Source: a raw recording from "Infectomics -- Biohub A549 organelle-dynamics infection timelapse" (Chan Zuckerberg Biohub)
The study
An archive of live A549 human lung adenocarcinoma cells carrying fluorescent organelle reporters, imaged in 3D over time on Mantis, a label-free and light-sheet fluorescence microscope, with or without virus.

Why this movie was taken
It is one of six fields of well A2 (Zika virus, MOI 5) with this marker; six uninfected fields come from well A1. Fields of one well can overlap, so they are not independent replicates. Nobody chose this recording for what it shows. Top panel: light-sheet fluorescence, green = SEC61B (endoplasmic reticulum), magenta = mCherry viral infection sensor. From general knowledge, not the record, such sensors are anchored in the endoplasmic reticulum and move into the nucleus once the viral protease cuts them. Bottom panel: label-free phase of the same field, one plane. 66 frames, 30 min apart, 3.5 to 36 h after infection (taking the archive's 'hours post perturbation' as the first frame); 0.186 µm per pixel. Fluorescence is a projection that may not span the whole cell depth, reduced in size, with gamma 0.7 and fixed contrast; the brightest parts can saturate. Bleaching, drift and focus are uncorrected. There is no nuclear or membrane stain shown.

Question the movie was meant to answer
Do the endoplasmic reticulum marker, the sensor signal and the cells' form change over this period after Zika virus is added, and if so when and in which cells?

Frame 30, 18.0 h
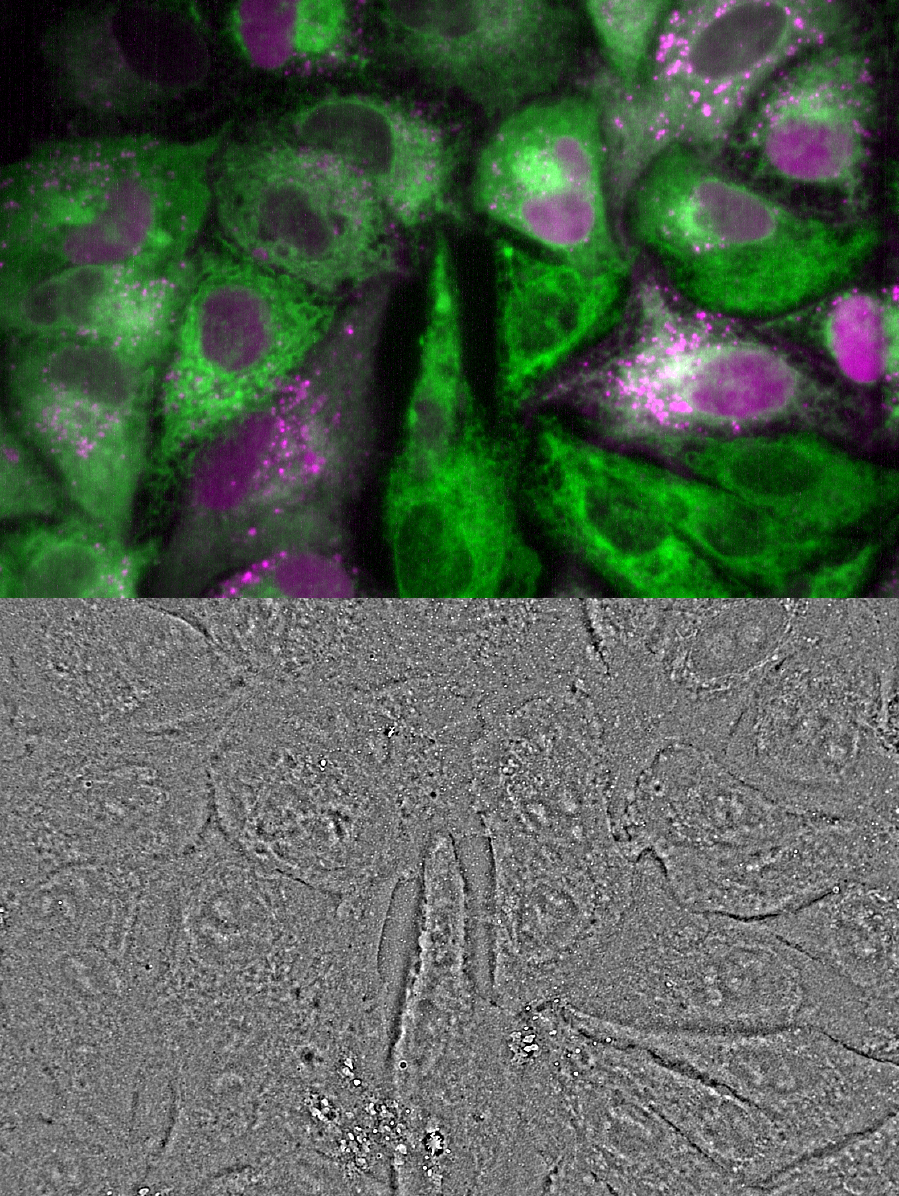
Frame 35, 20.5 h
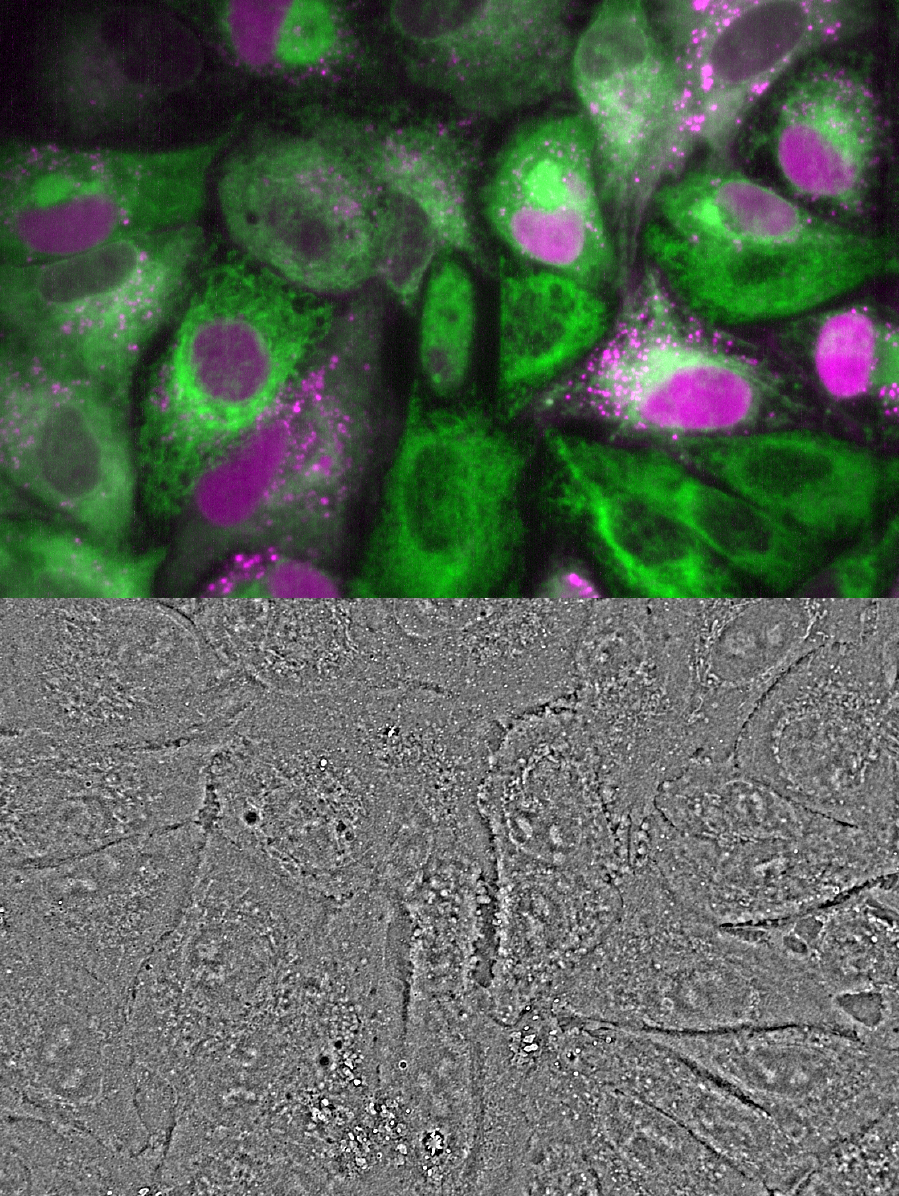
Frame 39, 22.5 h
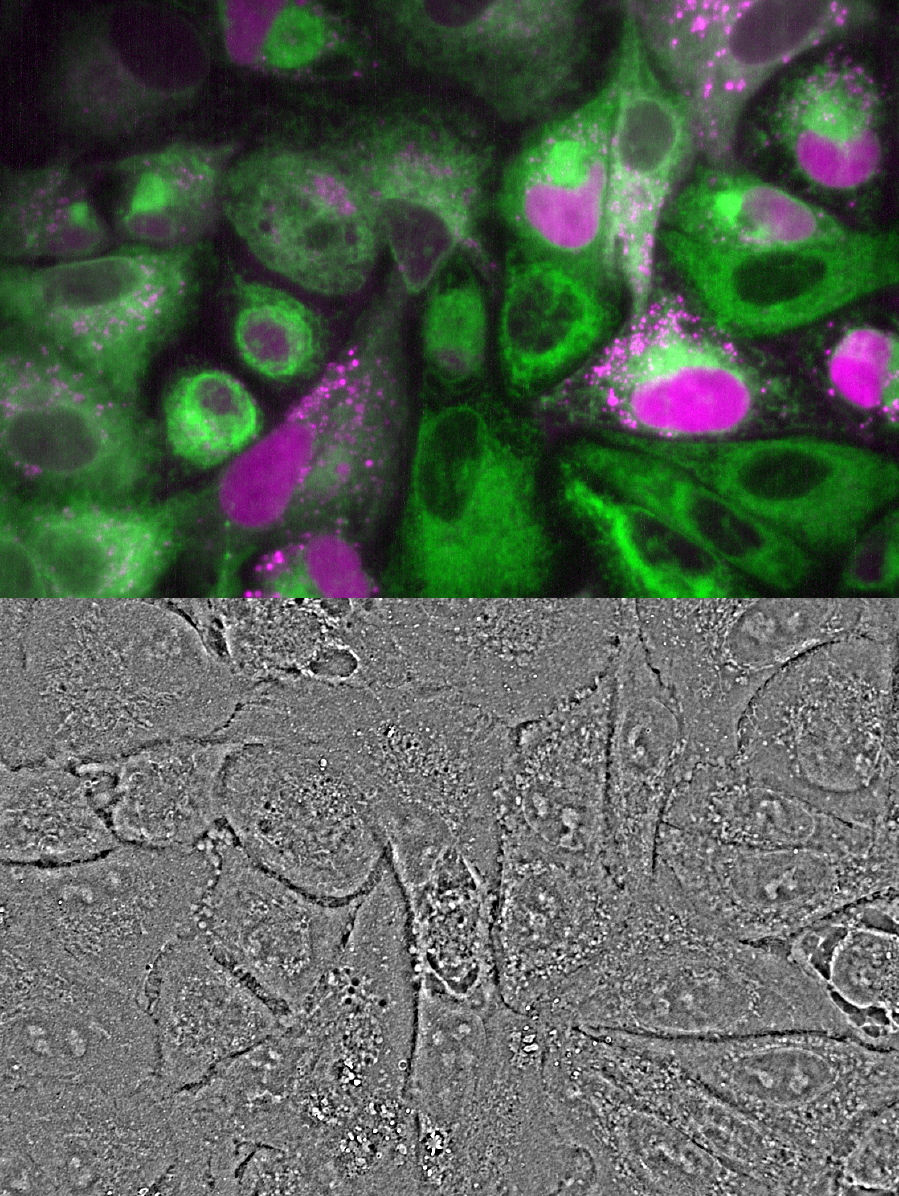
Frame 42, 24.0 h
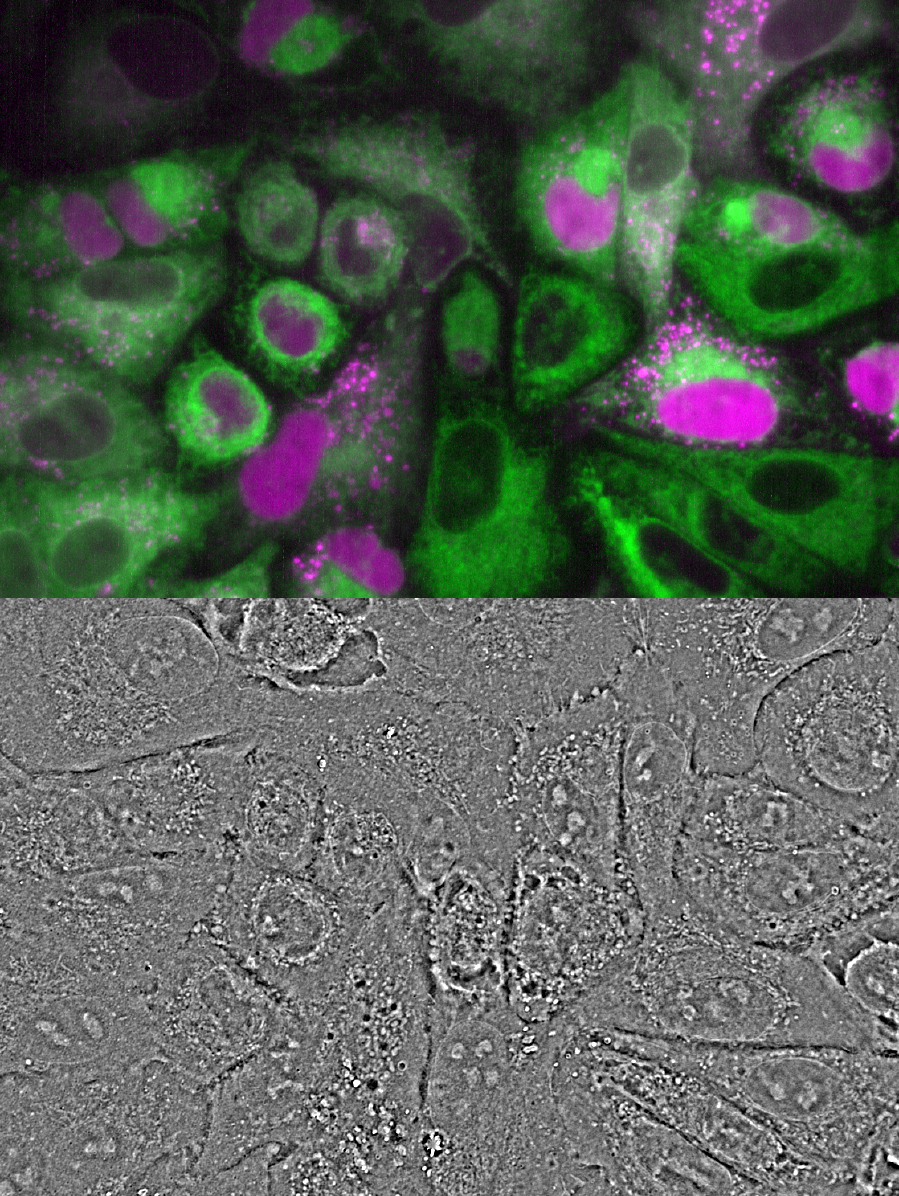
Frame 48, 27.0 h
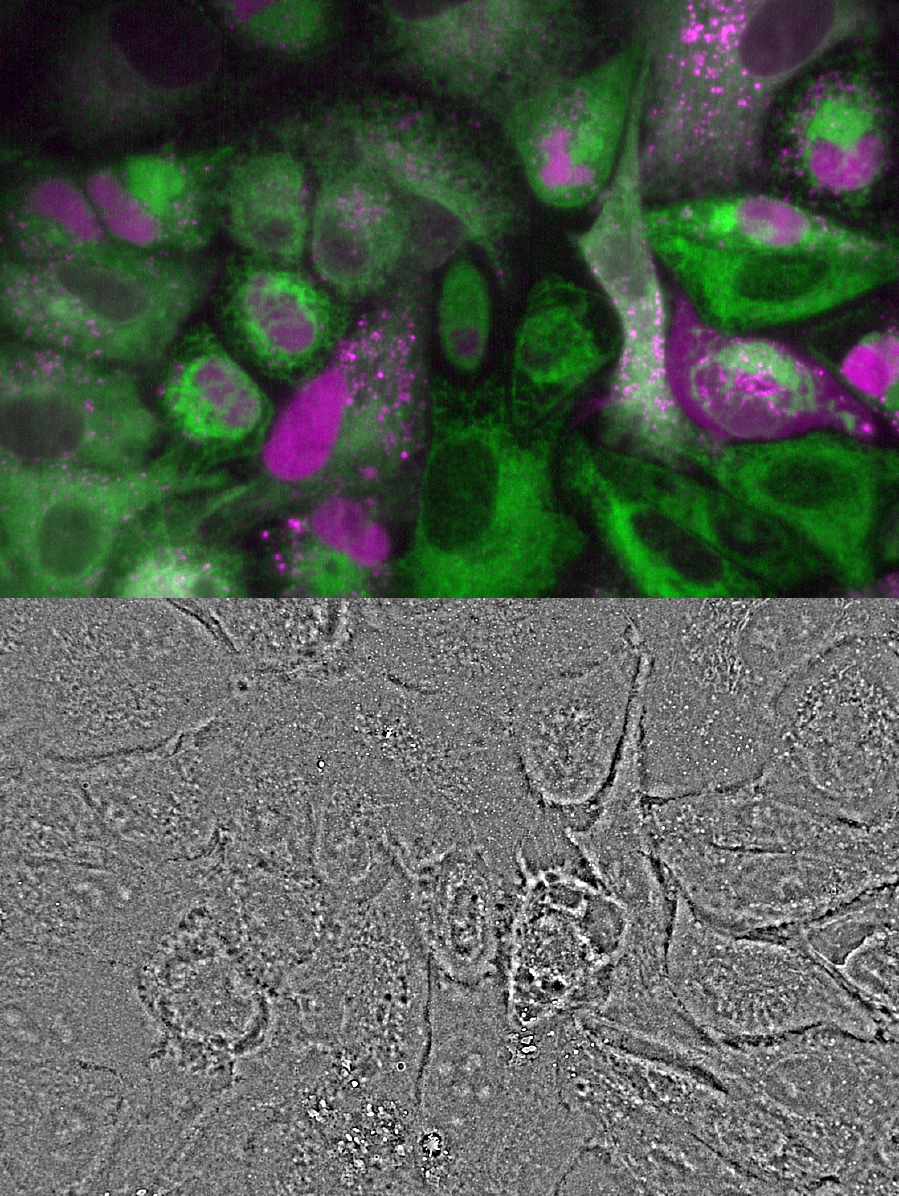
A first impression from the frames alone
The dense ER patch may become two before division, as if it follows the centrosomes. This cell had one juxtanuclear ER patch. As recorded at 21.5 h, two patches were visible when nuclear mCherry was lost, and at 22.5 h each of two cells carried one. A random ER mass need not split evenly. A mass held at the microtubule-organising centre could separate with the duplicated centrosomes, giving each daughter a ready-made compartment. That is inference, because no centrosome is labelled and one daughter's patch became indistinct by 24 h before a patch was seen again at 30 h.

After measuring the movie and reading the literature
Dense ER patch passes mostly to one daughter
In both Zika-exposed cells that we could watch divide while carrying a dense patch of endoplasmic reticulum, the patch stayed visible through division and went almost wholly to one daughter cell instead of splitting evenly between the two.

What could not be tested comes first: there is no centrosome, chromosome or viral-protein marker, so neither the viral identity of the patch nor any centrosome link is shown. The test that could be run, whether a patch splits one half to each daughter, went against the first reader in 2 of 2 dividing patch-bearing cells.

Zika and related viruses gather the endoplasmic reticulum (ER) into a dense patch beside the nucleus. In the focal cell, two patches at 21.5 h and a focus in each daughter at 22.5 h are real. But a second focus existed from about 18 h and was equal to the first at 19.5 h; the two joined by about 21 h, then appeared as two again, 62:38. At 22 h, which the reader skipped, one kinked mass held at least 96% of the signal, with a faint spot opposite. At 22.5 h one daughter had 87-91%, at 23 h 94-98%. The small focus faded and a patch grew on the other side of that nucleus from about 28-30 h.

An automatic search for loss of nuclear sensor then found a second case in another field of the same well. Here one large patch stayed single through sensor dispersal and rounding, and at 34.5-35 h sat in one daughter while the other had no dense component. No two-patch stage appeared.

One-or-two patches are explained by published merging of Zika-induced ER clusters. Nor is an inherited half needed: both sisters of a cell that divided at about 13.5 h without a compact patch built one by 18-19.5 h.

The surviving claim is that, in 2 of 2 events, a dense ER body persists through mitosis and passes mainly to one daughter. It resembles aggresomes, which stay at one spindle pole and go to one daughter. Being held at one pole and falling by chance on one side of the furrow cannot be told apart.

Against it: three comparison divisions were also somewhat unequal, with the smaller daughter holding 0.29-0.47 of dense green against 0.05-0.10 in the focal cell. The projection may miss depth; patch signal nearly doubled in one daughter within 30 min and halved on rounding in the second cell. Projection could therefore distort the ratios and might hide a fragment, but it is less likely to produce a lasting inequality in two cells. Frames are 30 min apart and both cells share one well. The scan misses some divisions, so the count is a minimum.

There is no source paper, and I found none following a flavivirus ER compartment through division. Z-stacks every few minutes with centrosome and viral markers would decide.

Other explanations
1. Patch splits with duplicated centrosomes, one half per daughter (first reader). FOR: two patches at 21.5 h; the centrosome associates with the Zika viroplasm; mass and faint spot on opposite sides at 22 h. AGAINST: two foci 2-3 h earlier; one mass with >=96% at 22 h; about 9:1 outcome; second cell keeps one patch throughout and one daughter lacks it. About 0.05.
2. Patch stays with one centrosome, like an aggresome. FOR: outcome matches in 2 of 2. AGAINST: untested, no centrosome, spindle or chromosome marker; in 1 of 2 the other daughter also got a focus. About 0.35; a mechanism for the preferred account.
3. A bulky body falls on one side of the furrow by chance. FOR: needs nothing special. AGAINST: nothing here. About 0.45; not separable from 2.
4. Projection or depth hides a second half. FOR: the projection may not span the cell; right-daughter signal rises from 722 to 1325 in 30 min; the patch in the second event dims on rounding (1493 to 641). AGAINST: inequality persists at several later frames and recurs in a second cell. About 0.1.
5. Second patch belongs to a neighbour. AGAINST: one phase outline encloses both. Below 0.05.
6. Patch dissolves in mitosis and re-forms. AGAINST: dense at every frame in both cells. About 0.05; fast change between frames is not excluded.

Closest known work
Nearest for the inheritance: PMC1750924 (opened, passages read): polyglutamine aggresomes persist through mitosis at one spindle pole and pass to one daughter; new ones can form later. Same: one-sided inheritance of a juxtanuclear body. Differs: protein aggregate, no virus, not ER membrane. Left as new: the same outcome for an ER patch in Zika-exposed cells, 2 of 2 events.
Nearest for the patch: PMC10754076 (opened, passages read): live Zika-infected HeLa; ER clusters arise at many sites, grow, merge and converge beside the nucleus, reported independent of microtubules. Same: the patch and merging foci. Differs: passages returned for mitosis, division and daughter described no dividing cells.
PMC8699624 (opened, passages read): centrosome within the toroidal Zika viroplasm; few infected mitoses, normal spindles; viroplasm formation not significantly impaired without centrosomes. Inheritance not described in the passages read.
PMC13337110 (opened, passages read): normal HeLa mitosis shares ER about equally; loss of RTN4 makes it unequal. No infection.
PMC9640912 (opened, passages read): dengue ER/protease reporter filmed live; no passage on cell division returned.
PMC7708840 (abstract only, not opened): dense central ER matrix in Zika infection.

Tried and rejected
My first visual search missed the second dividing patch-bearing cell; the automatic scan found it. That scan recovered the focal division (positive control) but not every division known by eye (for example the one), so 2 events is a minimum. Its other flags included cell loss, moving nuclei and a defocused frame 45, seen in two fields.
Blob detection with a local-median background joined the patches at 21.5 h; replaced by thresholds and boxes. In frame 23 h, threshold 0.3 leaves only 27 in the smaller focus.
The left-daughter maximum over time was contaminated by a neighbour; not used.
A patch-bearing cell in field 001000 shrank at about 19 h and left fragments, with no patch-bearing pair of daughters; not counted.
Field 002000 cells with several blobs showed no division in the sampled frames: several patches occur outside mitosis.
A sensor-positive cell without a compact patch in field 002001 divided at about 22-23.5 h; uninformative.

